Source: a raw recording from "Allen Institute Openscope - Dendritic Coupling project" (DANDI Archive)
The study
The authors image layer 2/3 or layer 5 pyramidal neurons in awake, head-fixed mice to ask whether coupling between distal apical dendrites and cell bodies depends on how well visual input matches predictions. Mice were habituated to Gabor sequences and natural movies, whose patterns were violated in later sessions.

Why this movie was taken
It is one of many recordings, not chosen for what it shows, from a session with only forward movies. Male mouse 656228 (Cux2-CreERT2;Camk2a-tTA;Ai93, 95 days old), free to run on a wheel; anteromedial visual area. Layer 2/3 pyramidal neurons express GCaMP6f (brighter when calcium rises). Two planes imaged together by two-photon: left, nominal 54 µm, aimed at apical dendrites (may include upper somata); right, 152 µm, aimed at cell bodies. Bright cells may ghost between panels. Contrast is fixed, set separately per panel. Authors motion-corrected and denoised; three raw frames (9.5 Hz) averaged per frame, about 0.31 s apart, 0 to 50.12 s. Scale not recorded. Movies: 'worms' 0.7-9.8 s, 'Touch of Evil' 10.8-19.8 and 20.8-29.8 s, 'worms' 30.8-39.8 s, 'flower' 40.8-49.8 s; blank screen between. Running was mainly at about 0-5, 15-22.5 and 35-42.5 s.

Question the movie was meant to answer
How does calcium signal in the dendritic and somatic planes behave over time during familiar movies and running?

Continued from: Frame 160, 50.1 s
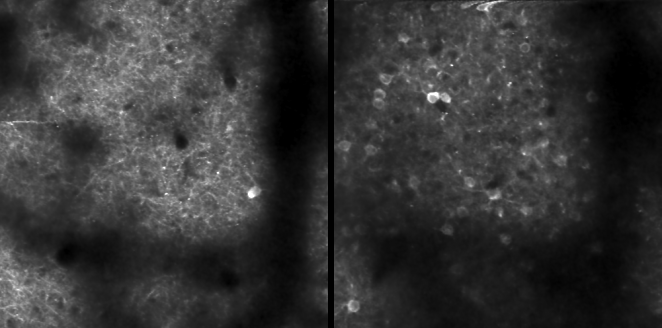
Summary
Layer 2/3 pyramidal neurons collect input on apical dendrites and fire from their somata. GCaMP6f reports calcium from spikes in both compartments, plus local synaptic or dendritic-spike calcium in the branches. Here, activity came as brief, staggered bouts in a few cells and branches over a mostly steady background. A beaded process lit at 5.4 s, and bent and curved dendrites flared at 7.6 s with an elongated body in the somatic plane. A soma at the vessel-shadow edge rose at 11.3 s, and probably the same cell rose again near 18 s, together with a smaller soma, a fork and other dendritic segments. An upper soma followed at 18.9 s. Several cells rose between 22.4 and 24.0 s, including the left of two touching cells at 23.0 s. Activity was sparser from about 25 to 31 s, then that touching cell was active in three waves from about 32 to 36 s. The richest dendritic sequence, 35.9-38.8 s, passed through successive sets of branches, two of them seen before, while most ring-shaped somata barely changed. The shadow-edge soma stayed bright from 39.7 to about 41.9 s, with the fork flaring again at 41.6 s, and the field ended mostly quiet.

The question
The movie answers partly. It shows sparse, asynchronous calcium transients in both planes, during running and rest, and no sharp population-wide change at movie onsets or offsets. Three groups rose together across planes more than once: the fork with the shadow-edge soma (18 and 41.6 s), the bent and curved dendrites with the elongated body (7.6 and 37.5 s), and the short and curved segments with a compact deeper process (18.0, 27-28 and 36.6-38.5 s). The shadow-edge soma and the elongated body also rose without their dendrites, whereas these two dendritic groups flared clearly only with their partners. This one-sided pattern suggests coupling in which only some somatic events reach the tuft, as reported for layer 5 [PMC6974354]. Several larger bouts fell during or near running, and the diffuse signal rose by up to about 8% in each plane during the last run, but light scattered from bright cells may contribute. In this area running on average goes with lower activity during visual stimulation [PMC8967903], so the direction is not what the average would predict. The touching cell's rise overlapped a slow run at 30-32.5 s and continued at near rest. No dendrite was traced to its soma, vessels hide cells, and repeats are few, so movie preference and running effects remain unresolved.

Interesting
First, neighbouring dendrites that were active together at 37.8 s diverged at 38.1 s: one group faded while the other brightened. The first group had also flared alone at 7.6 s, which favours separate neurons over branch-specific dendritic spikes in one. I am confident of the divergence, fairly confident of two cells. Tracing the branches in a z-stack and imaging faster would test it.

Second, the fork flared during only two of the shadow-edge soma's three bouts, and for only part of the last. If they belong to one cell, spikes may load the tuft only during some bursts; back-propagating spikes are known to fail to evoke calcium in some layer 2/3 branches [PMC8979587]. Confidence is moderate, because two coincidences are few. Sparse labelling, with patch recording of evoked spike trains, would test it.

Third, the two touching cells stay brighter than most neighbours throughout, yet the left one still rose at 23.0 s and at 32-36 s. Strong expression or raised resting calcium could explain the high baseline. I am fairly sure of the brightness, unsure of the reason. Targeted electrical recording and a calcium-insensitive co-label would distinguish these.

